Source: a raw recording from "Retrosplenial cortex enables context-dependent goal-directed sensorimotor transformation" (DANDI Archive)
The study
Thirsty head-fixed mice learn to lick for water within 1 s of a 3 ms whisker deflection, but only in one of two background noises, which alternate every 20 trials; licking after a 10 ms tone is always rewarded. The authors ask how context changes cortical activity from sensation to movement.

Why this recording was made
It is one of many sessions imaging dorsal cortex during the task; nobody chose it for what it shows. Awake female mouse PB187 (C57BL/6; exact line inferred) carries jRGECO1a, brighter when population calcium rises; blood volume also alters brightness. Widefield view of left dorsal cortex through the skull, without single-cell resolution: anterior right, lateral up, midline along the bottom; top right is outside the brain. Approximate atlas positions (x, y %): whisker S1 (36,42), tongue/jaw S1 (61,41), whisker M1/M2 (70,81), retrosplenial (43,90). One dF/F panel, -2.3% (black) to +11.0% (white), each pixel's 25th percentile subtracted; no haemodynamic, motion or bleaching correction. 200 frames, 0.15 s each (15 raw frames averaged), 0-29.85 s. Events: 2.9 s whisker, pink noise (rewarded), lick ~3.3 s, water; 11.7 s no stimulus, no lick response; 22.2 s whisker, brown noise (unrewarded), lick ~22.6 s, no water; 29.4 s tone, lick ~29.8 s, water. Other movements are unlisted.

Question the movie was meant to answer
Where and when does cortical brightness change around the stimuli, licks and no-stimulus trial, and do the two whisker trials differ?

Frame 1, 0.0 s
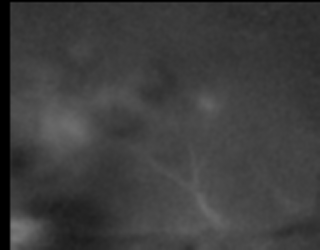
The dorsal cortex of an awake, thirsty mouse is seen here as a network of linked areas. jRGECO1a pools calcium over many neurons and their processes, so each patch reports population activity, not single cells. From other work, whisker deflection drives brainstem and thalamus, then whisker S1 within tens of milliseconds, and soon after whisker motor cortex; licking engages tongue/jaw sensory and motor areas. The task tests whether background noise changes how the same whisker input becomes a lick. At 0.15 s per frame, the first relay steps will merge.

Nearly 3 s before the first deflection, the cortex is close to its low baseline but not silent. Modest activity sits in a patch posterior to whisker S1, probably visual or parietal association cortex, and in a small focus at tongue/jaw S1, which could reflect slight orofacial movement or spontaneous activity. Whisker S1 is uneven and mostly low, and whisker motor cortex shows no distinct focus. The brighter posterior-medial corner is harder to assign, lying near the edge and midline. A branching vessel running toward the midline stands out from the tissue, probably through blood volume or slight brain motion, so slow or vessel-shaped changes should not be read as neuronal calcium.

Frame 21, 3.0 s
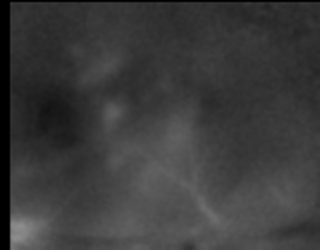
Whisker cortex has probably responded to the deflection delivered about 0.1 s earlier: a compact focus sits close to the atlas position of whisker S1, and a weaker one lies lateral to it at the position of whisker S2. In other mice a single whisker deflection evokes two such foci (PMC8285666), with S2 lagging S1 by only about 3 ms (PMC6972923), so both fall within one frame here. One trial cannot prove it, but the pairing makes a chance focus less likely: a focus near whisker S1 at 2.0 s, without a listed stimulus, had no S2 partner.

Before the stimulus, activity kept shifting. The posterior patch dropped within 0.5 s, returned nearer the midline at 1.1-1.5 s, faded briefly and came back at 2.0-2.4 s; retrosplenial cortex brightened by 2.5 s. Such fluctuations probably reflect arousal, movement or internal state. Now the posterior area is low, while limb S1 and medial cortex are diffusely raised. Limb S1 had already begun to rise in the frame containing the deflection, so body movement is likelier than spread from whisker S1. Frontal-medial cortex is only slightly raised, with no distinct whisker motor focus. Tongue/jaw S1 stays low, consistent with the lick still lying ahead.

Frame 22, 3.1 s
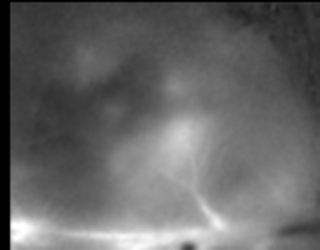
Activity has spread from the early whisker foci to much of the dorsal cortex within one frame, just before the listed lick. Limb S1, between whisker S1 and whisker motor cortex, rises most, from about 2.5% to 8%, suggesting a paw or postural movement as the mouse begins to respond. Frontal and medial cortex also rise, with a mild anterior-medial focus, perhaps premotor cortex involved in licking, while whisker motor cortex has only the diffuse increase. A small new focus lies just posterior and lateral to tongue/jaw S1, possibly in face cortex.

The whisker S1 and S2 foci barely strengthen and stand out less from their surroundings, as expected when a brief sensory drive passes. A separate patch appears more posteriorly, near auditory cortex, and posterior cortex stays relatively low. The increase is therefore uneven, as expected if movement-related or arousal input recruits some networks more than others. The midline and branching vessel brighten sharply too, probably partly through brain motion or blood, since mice with a calcium-insensitive label also show smaller midline and frontal rises in a similar task (PMC8285666); some of the broad rise may share this cause.

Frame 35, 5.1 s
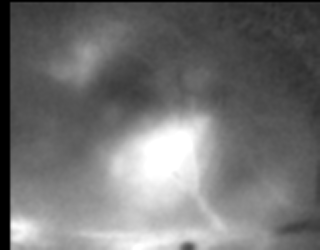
Licking and probably drinking dominate first, then a separate limb or body movement takes over. By 3.5 s, just after the listed lick, the face focus has been joined by tongue/jaw S1, which is briefly the strongest site, and an arc through frontal cortex rises with them, probably combining tongue feedback with motor drive. Whisker S1 stays low, and a region near whisker motor cortex lags its surroundings. Frontal and limb activity then wane, while face and tongue/jaw S1 stay raised until about 4.7 s, as expected from continued licking for water.

By 4.8 s their compact focus has collapsed, and limb S1 surges past the top of the scale and widens by 5.1 s. No listed event explains this; paw movement, grooming or a postural shift is likely. The midline and vessel dim as tongue/jaw cortex peaks and again as limb S1 surges, so neither rise simply follows the vessel signal. A posterior-lateral patch strengthens together with limb S1. It lies nearer auditory cortex than the S2 focus seen at 3.0 s, so it is probably a different, movement-linked activity and does not count against the earlier whisker reading.

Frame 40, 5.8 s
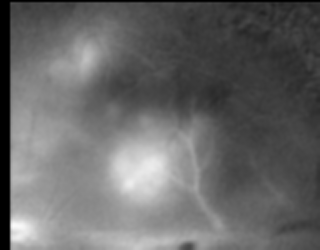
The body-movement response now winds down unevenly. Limb S1 falls from its peak within about 0.3 s and shrinks from its anterior side, while its posterior-medial part stays strongly active. Forelimb cortex lies anterior-lateral to hindlimb and trunk cortex in mouse S1, so activity probably persists longest in hindlimb or trunk areas, perhaps as the mouse adjusts its posture. Calcium unbinding from jRGECO1a contributes to the fade, but cannot alone explain why one part persists.

As forelimb activity falls, posterior cortex, probably visual and parietal, rises from 5.4 s and roughly doubles by 5.7 s, suggesting a change in arousal or movement state; blood volume could contribute to this diffuse rise. Whisker S1 rises with it to about 3.8% at 5.6 s but forms little separate focus, so this is more like spread of the posterior rise than a touch response. Tongue/jaw S1 and frontal cortex are low, giving no sign of strong licking. The posterior-lateral patch weakens, then rebounds at 5.8 s. It lies nearer the expected auditory cortex than S2, though the atlas fit is too rough to exclude neighbouring somatosensory cortex.

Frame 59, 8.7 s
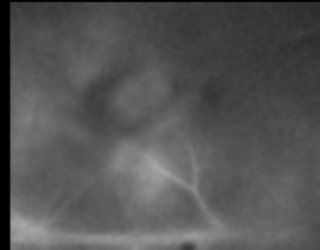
The limb areas did not simply wind down, as I suggested at 5.8 s: they were driven again before falling quiet. Limb S1 stayed active through 6.8 s, then surged at 7.2-7.4 s and spread anterior-laterally, probably recruiting forelimb as well as hindlimb or trunk cortex. A second bout of stepping, grooming or postural adjustment would fit. The anterior-lateral part weakened first, while the hindlimb or trunk core held about 8% until 8.4 s, then fell to 4.5% within one frame at 8.7 s, suggesting that sensory and motor drive had just ended. The medial vessel branch still stands out then, so vascular or motion effects remain.

The posterior-lateral patch held through the limb surge and faded with limb S1, which favours a movement-linked role, whether it lies in auditory or neighbouring somatosensory cortex. Posterior cortex had already lost much of its diffuse rise by 7.2 s. At 8.7 s a weak patch lies anterior-lateral to whisker S1 without a listed deflection, perhaps reflecting whisking or spontaneous activity. Tongue/jaw S1 shows no compact focus, so renewed licking is unlikely.

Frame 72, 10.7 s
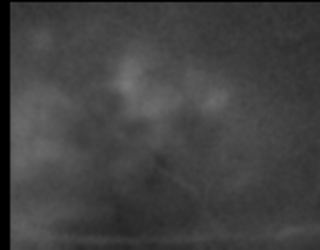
Limb cortex has gone quiet, and the cortex returns to the shifting local activity seen before the first whisker stimulus. Most of the remaining limb S1 signal is lost by 9.0 s, apart from a brief, small return near 9.6 s. The vessel and midline fade more slowly, through 10.7 s, supporting a vascular contribution. Limb and retrosplenial cortex end low, perhaps from reduced drive, though blood-volume absorption after earlier activity could also darken them.

Posterior cortex, probably visual or parietal, rises by 10.1 s and weakens by 10.7 s. Tongue/jaw S1 builds from 9.6 s to a compact peak at 10.4 s, but frontal cortex shows no arc like that during the rewarded lick, so a small jaw or face movement seems likelier than full licking. Patches lateral and anterior to whisker S1 rise, fade at 10.4 s and return, possibly with whisking or spontaneous activity. With no listed stimulus, they show how variable the background is for judging single-trial whisker responses.

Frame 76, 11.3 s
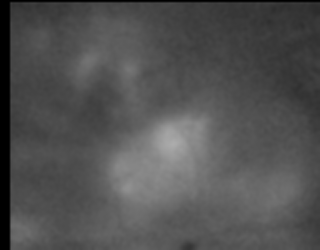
Limb and trunk cortex switches on again, about 0.4 s before the no-stimulus trial at 11.7 s, so no listed event can have driven it. A small posterior-medial focus, probably hindlimb or trunk S1, appears faintly by 10.9 s. At 11.1 s it strengthens and a second focus joins it anterior-laterally, probably forelimb S1. By 11.3 s both sit within one broad active area, strongest at the forelimb site, and anterior-medial frontal cortex rises more weakly. This order suggests a new bout of stepping or postural adjustment, with frontal motor areas contributing or receiving feedback. The midline and vessel have faded as limb cortex rises, so a bright-vessel artefact is unlikely to explain it.

Beforehand, a patch just anterior-lateral to whisker S1 strengthens at 10.8 s and is largely gone by 11.1 s, perhaps reflecting whisking. The more posterior-lateral patch appears as limb cortex ignites, again favouring a movement-linked role. Posterior cortex and tongue/jaw S1 decline, so renewed licking is unlikely.

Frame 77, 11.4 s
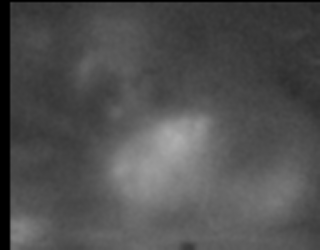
Limb and trunk cortex holds its activity rather than igniting further, about 0.3 s before the no-stimulus trial. The forelimb site is hardly brighter, but the tissue between it and the hindlimb or trunk site fills in, so the two foci now merge into one band. Continuing paw and postural feedback probably recruits neighbouring body representations, with lateral connections and slow jRGECO1a decay helping to blur them. Anterior-medial frontal cortex stays active and slightly more distinct, consistent with sustained motor involvement.

The posterior-lateral patch fades while limb cortex stays high, so its link to movement is looser than I suggested; it may respond mainly at movement onset. A second patch, just lateral to whisker S1, also largely disappears. A tiny, weak spot appears near whisker S1 with no deflection delivered, too faint to separate from background fluctuation. Tongue/jaw S1 shows no separate focus, giving no sign of licking.

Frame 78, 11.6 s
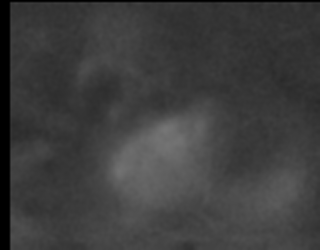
Limb and trunk cortex is already losing activity about 0.1 s before the no-stimulus trial, so this decline cannot be a response to it. The forelimb site falls most and now barely exceeds the hindlimb or trunk site, whose posterior edge holds up better. This resembles the uneven fade at 5.8 s, and probably means that paw-related drive eased first while postural or hindlimb input continued. Anterior-medial frontal cortex weakens too but remains distinct, consistent with motor drive waning alongside sensory feedback.

Nearly the whole cortex dims in this single frame, and the posterior-medial corner loses its bright patch. A drop this broad and fast is hard to explain by jRGECO1a decay in limb cortex alone; a brain-wide fall in arousal-related input is possible, but brain motion could contribute. Whisker S1 keeps only its faint spot, and tongue/jaw S1 stays low, giving no sign of licking.

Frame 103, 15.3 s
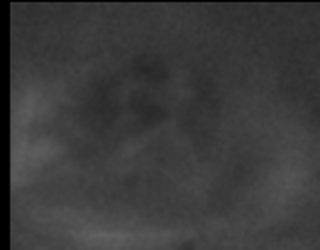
As the no-stimulus trial begins at 11.7 s, posterior cortex, probably visual, falls silent: it drops from about 0.5% to -2% within one frame, stays there through 12.0 s and recovers by 12.8 s. So fast and local a loss is probably a pause in firing, since blood-volume changes are usually slower. One coincidence cannot show that the trial caused it, and limb and frontal activity were already falling. By 12.2 s the hindlimb or trunk area is below its surroundings and a band lateral and anterior to whisker S1 is active. By 12.8 s this band has become a rounded patch, with a small focus near tongue/jaw S1, so whisking or a jaw movement is likely; no lick-like frontal arc appears.

After a lull at 13.5 s, limb S1 and medial cortex rise together by 14.1 s with a weak posterior-lateral patch, and all fade again after 14.7 s, so that patch does not signal only movement onset. A compact whisker S1 focus at 14.7 s, without a listed deflection or an S2 focus, shows that whisker S1 alone can light up spontaneously or with whisking. By 15.3 s these areas are quiet, with modest posterior and midline activity.

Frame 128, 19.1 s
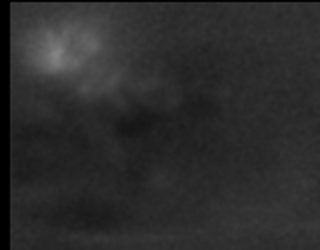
Without any listed event, activity passes between sensory areas in turn. At 15.9 s the posterior-lateral patch and posterior cortex, probably visual, are raised. By 16.5 s a compact focus just anterior-lateral to whisker S1 peaks with a smaller frontal one, close to the expected anterolateral motor cortex, perhaps linked sensory and motor activity during a whisker or face movement. Both are largely gone by 17.1 s, while posterior cortex stays raised.

Nearly the whole cortex is low by 17.9 s, and the branching vessel is now darker than its surroundings, so blood volume or motion may contribute. From 18.3 s a far posterior-lateral patch returns, with a neighbour nearer whisker S1. At 18.6 s limb S1, retrosplenial and frontal cortex rise together for about one frame, limb S1 to 4%, probably a brief body movement, and then collapse. The patch began before this rise and is compact and dominant at 19.1 s while limb S1 is quiet, so movement does not explain it. It also lies farther posterior than the patch that followed limb movement at 4.8-7.4 s, so two neighbouring sites are probably involved; auditory cortex is a candidate. The background noise changes somewhere between the two whisker trials, but its timing is unlisted, so a response to that switch is only a guess.

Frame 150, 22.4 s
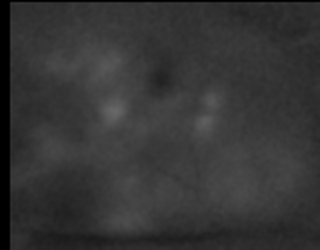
Whisker cortex has probably responded to the 22.2 s deflection in brown noise: about 0.2 s later compact foci sit almost exactly at whisker S1 and whisker S2, in the same two places as at 3.0 s. Unlisted foci had come and gone near whisker S1 at 14.7 s and 20.7-21.9 s, but none had an S2 partner like this, which strengthens the sensory reading in both trials. So the unrewarded cue also reaches both whisker areas. Two small foci at and just anterior to tongue/jaw S1 are present too, but they were already there in the preceding frames, so the cue need not have caused them; slight orofacial movement may have been under way. Frontal cortex rises only diffusely, shortly before the lick listed at 22.6 s.

Beforehand, posterior and retrosplenial cortex dropped deeply at 19.8 s, when the posterior-lateral patch had almost vanished. The patch returned at 20.1 s as a band from whisker S1 to limb S1 joined the loss. Most of this had recovered by 20.4 s, suggesting a brief loss of excitatory drive, though motion may contribute. Limb cortex and the vessels were dark at 21.3 s, probably partly from blood absorption or motion, and this eases by 22.4 s.

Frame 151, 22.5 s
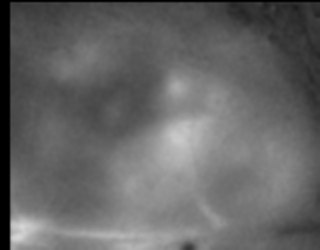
The unrewarded whisker cue now leads into much the same movement-related state as the rewarded one: within a single frame, around the lick listed at ~22.6 s, most of dorsal cortex rises, limb S1 most strongly. As at 3.1 s, this broad rise comes one frame after the whisker foci. The small focus posterior-lateral to tongue/jaw S1, probably face cortex, appears as it did then, and anterior frontal cortex rises in an arc. The mouse is probably recruiting jaw, tongue and paw together as it licks, so brown noise did not block this response.

Whisker S1 keeps only a faint focus within a relatively low area, suggesting that its brief sensory drive is passing or that inhibition limits it. The centre of whisker motor cortex also lags its surroundings. The vessel and midline flip from dark to bright, so brain motion probably inflates the broad rise but cannot easily explain its regional pattern.

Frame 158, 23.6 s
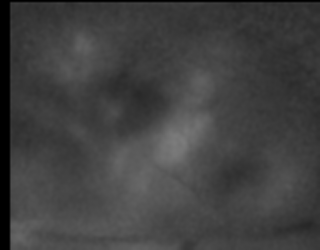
The mouse appears to lick briefly and then stop, leaving limb activity to outlast face and tongue activity. Just after the 22.6 s lick, the face focus strengthens and spreads anteriorly toward tongue/jaw S1, and the frontal arc stays high until about 23.0 s. As in the rewarded trial, this probably combines tongue feedback with motor drive, but tongue/jaw S1 reaches only about 6.4%, against 8.7% at 3.5 s, and does not overtake the face focus. Frontal and tongue/jaw activity then wane, and the compact face focus has collapsed by 23.4 s, about 0.8 s after the lick. With water, that focus lasted about 1.5 s. Here limb S1 holds until 23.3 s and then fades through 23.6 s. Missing water and fewer licks could explain the shorter, weaker tongue/jaw activity, but two trials cannot prove it.

The region around whisker S1 and central whisker motor cortex stay below their surroundings, perhaps through inhibition or weak drive during licking. The vessel and midline dim step by step from 22.7 to 23.6 s, whereas they stayed bright for seconds after the rewarded lick, so settling brain motion or blood changes probably exaggerate the decline.

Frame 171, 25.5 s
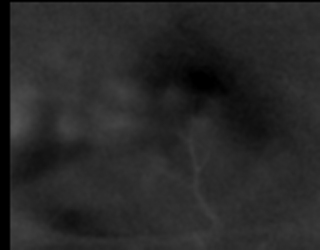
The mouse seems to pass from movement into quiet wakefulness, and cortical areas begin to rise and fall separately. Limb S1 fades by 24.1 s, leaving a posterior-medial patch, probably trunk or hindlimb cortex, that peaks near 24.6 s, nearly vanishes and briefly returns at 25.2 s. A focus anterior-lateral to whisker S1 also appears at 24.6 s, and one nearer whisker S1 at 25.2 s. With no deflection delivered, whisking or spontaneous activity is likely.

Tongue/jaw S1 then falls sharply between 24.9 and 25.2 s, and by 25.5 s the depression extends through frontal cortex, resembling the arc active during licking. Posterior cortex dips alongside it, followed by a spot in posterior retrosplenial cortex. Blood absorption after licking could deepen the tongue/jaw and frontal loss, but the speed and the neighbouring whisker rise favour local pauses in firing, perhaps like the slow fluctuations described in quietly awake mice. The renewed vessel contrast keeps motion and blood volume in play.

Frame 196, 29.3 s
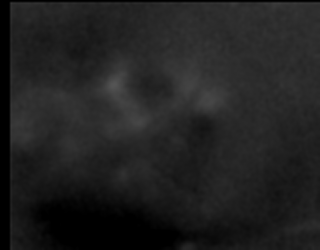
Without any listed event, the cortex passes through local silences that move from area to area, as in quiet wakefulness. The depression at and anterior to tongue/jaw S1 deepens first and posterior cortex, probably visual, falls with it: both are below the scale at 25.7-26.0 s. Posterior cortex then swings from about -1.9% to +1.8% within one frame, and by 26.4 s it is raised together with a patch anterior-lateral to whisker S1. Much of cortex dims again around 26.9 s, before a tongue/jaw focus appears at 27.3 s. Posterior cortex drops below the scale a second time at 27.5-28.2 s, with the patch lateral to it and face-related areas active at 28.1 s, and recovers by 29.1-29.3 s as posterior retrosplenial cortex falls just as deeply. Such quick reversals weaken blood absorption left over from licking as the cause; neurons in each area probably pause together when excitatory input fails or inhibition dominates. The midline strip stays dark from 26.4 s, so blood in the sinus may contribute to the retrosplenial loss.

At 29.3 s, 0.1 s before the tone, tongue/jaw S1 and a band lateral to and reaching whisker S1 are already active, perhaps from slight face movement, so the tone and lick will begin from an uneven baseline.

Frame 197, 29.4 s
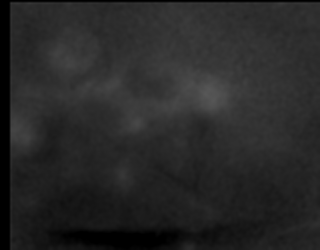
Auditory cortex may have begun to respond to the tone at about 29.4 s: a broad, weak patch appears in far posterior-lateral cortex, where activity was low one frame earlier. In other work, sound reaches auditory cortex within tens of milliseconds, so this frame could catch the response's start. The timing fits and the patch lies slightly posterior to the expected auditory site, but a patch in much the same place arose at 19.1, 20.1 and 28.1 s without listed events, so one trial cannot prove it.

Tongue/jaw S1 also strengthens and widens, about 0.4 s before the listed lick. Because it was active before the tone, continuing face movement is as likely as tone-triggered preparation. Limb S1 stays low and frontal cortex shows no arc, so the broad movement-related state has not begun. The area lateral to whisker S1 weakens as its neighbours change.

Retrosplenial cortex recovers about half of its deep loss within this one frame, as expected if excitatory input returns. Only a midline strip stays below scale, probably sinus blood or motion.

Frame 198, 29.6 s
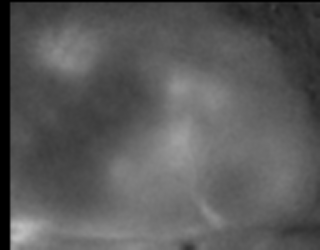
The tone now leads into the same widespread pre-lick state as both whisker cues, about 0.2 s before the listed lick. Limb S1 rises from near baseline within one frame, at a probable forelimb site and a weaker hindlimb or trunk site, while a frontal arc forms and central whisker motor cortex lags. The face focus posterior-lateral to tongue/jaw S1 overtakes tongue/jaw S1 itself. Three different trials thus converge on one pattern, which probably reflects preparing and starting to move more than the cue's modality.

The sensory entry point may differ: the far posterior-lateral patch, possibly auditory cortex, strengthens sharply and stands apart from the lower tissue around it. No comparably strong focus formed at this site as movement began in either whisker trial, which favours a tone response, although spontaneous patches there make one trial weak evidence. Neither whisker S1 nor S2 forms a focus, as expected without a deflection; whisker S1 lies within a relatively low band reaching posterior cortex.

The vessel and midline again flip from dark to bright, so brain motion probably inflates the broad rise, but not its separate foci.

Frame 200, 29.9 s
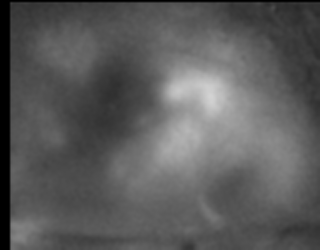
Licking itself now takes over from preparation, and activity moves through the face map in order. The face focus posterior-lateral to tongue/jaw S1 strengthens first, by 29.7 s. At the listed lick, activity extends anteriorly and tongue/jaw S1 becomes the strongest site, forming a hooked band with the face focus. The same one-frame lag followed the rewarded whisker cue, at 3.3 and then 3.5 s. Jaw or lip movement may precede tongue protrusion and spout contact, which would add sensory feedback. Limb S1 and the frontal arc stay raised, while central whisker motor cortex lags. The possible auditory patch fades over the same two frames, as expected after a brief tone, though slow jRGECO1a decay could prolong its signal.

Whisker S1 lies in a band that deepens, again suggesting inhibition or weak drive during licking. The midline and posterior-medial corner dim as tongue/jaw cortex brightens, so global motion cannot explain this rise.

Both whisker trials and the tone trial thus share a lick-related pattern. The clearest whisker-trial difference was stronger and longer tongue/jaw activity with water, but single trials cannot establish a context effect.

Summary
Dorsal cortex works here as linked sensory and motor areas, each pooled by jRGECO1a into one population signal. At least three influences seem to shape it: sensory input, movement with its feedback, and internal state. Both deflections were followed by paired foci at whisker S1 and S2 (3.0 and 22.4 s), the two-site response known from other mice (PMC8285666), and the tone by a possible auditory patch (29.4-29.6 s). Within one or two frames, each cue led to a shared pre-lick state in limb S1 and frontal cortex (3.1, 22.5, 29.6 s), and face and tongue/jaw cortex then strengthened during licking (3.5, 22.8, 29.9 s).

Much of the activity had no listed cause. Limb S1 surged at 4.8-5.1 and 7.2-7.4 s, was largely quiet by 9.0 s, and rose again at 11.1-11.4, 14.1-14.7 and, briefly, 18.6 s, probably with stepping, grooming or postural adjustment. Between bouts activity was low and shifted among areas, and local silences lasting 0.3 to 1.5 s crossed the cortex, as in quiet wakefulness.

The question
The movie answers partly. Where and when is fairly clear: whisker S1 and S2 probably respond first (3.0, 22.4 s), then limb and frontal cortex (3.1, 22.5 s), then tongue/jaw cortex with licking. In another session of this mouse, unlicked whisker trials also raised whisker S1 and S2 but brought no such immediate broad rise, which fits a movement origin for the second step. In the no-stimulus trial, limb activity began before 11.7 s and was already falling; posterior cortex dropped sharply at 11.7 s and face-related cortex rose at 12.2-12.8 s, but similar changes occurred without any trial.

The whisker trials look alike until the lick. Tongue/jaw activity then reaches about 8.7% and the face focus lasts about 1.5 s with water, against 6.4% and 0.8 s without. Reward, lick number and context cannot be separated in two trials, especially as the mouse licked in both. Spontaneous foci, blood volume and motion limit single-trial claims.

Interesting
1. Whisker S1 stayed 1-2% below the cortical median during all three licks, and central whisker motor cortex stayed below its frontal neighbours (clearest at 29.9 s). Low whisker S1 recurs in licked trials of another session and two other mice. Licking may suppress whisker circuits, or whisking may pause. I am fairly sure of the pattern, unsure of the cause. Whisker video, lick-aligned averages and recordings from inhibitory neurons would test it.

2. Deep local silences struck posterior cortex at 11.7-12.0, 19.8-20.3 and 25.7-26.1 s and again at 27.3-28.8 s, with others in tongue/jaw, frontal and retrosplenial cortex (25.2-29.3 s); some reversed within a frame. Areas may pause separately in quiet wakefulness, perhaps weakening cue processing. Confidence is moderate, because blood and motion remain uncorrected. Electrode recordings with pupil tracking and haemodynamic correction would test whether firing stops.

3. A focus posterior-lateral to tongue/jaw S1 rose a frame before that area dominated in both rewarded trials (3.3-3.5 and 29.7-29.9 s); without water (22.5-23.3 s) the focus appeared but tongue/jaw S1 never overtook it. Jaw or lip movement may precede tongue contact, and water may strengthen tongue feedback. Confidence is low to moderate at 0.15 s sampling; the unaveraged frames, orofacial video and touch mapping could establish the order.

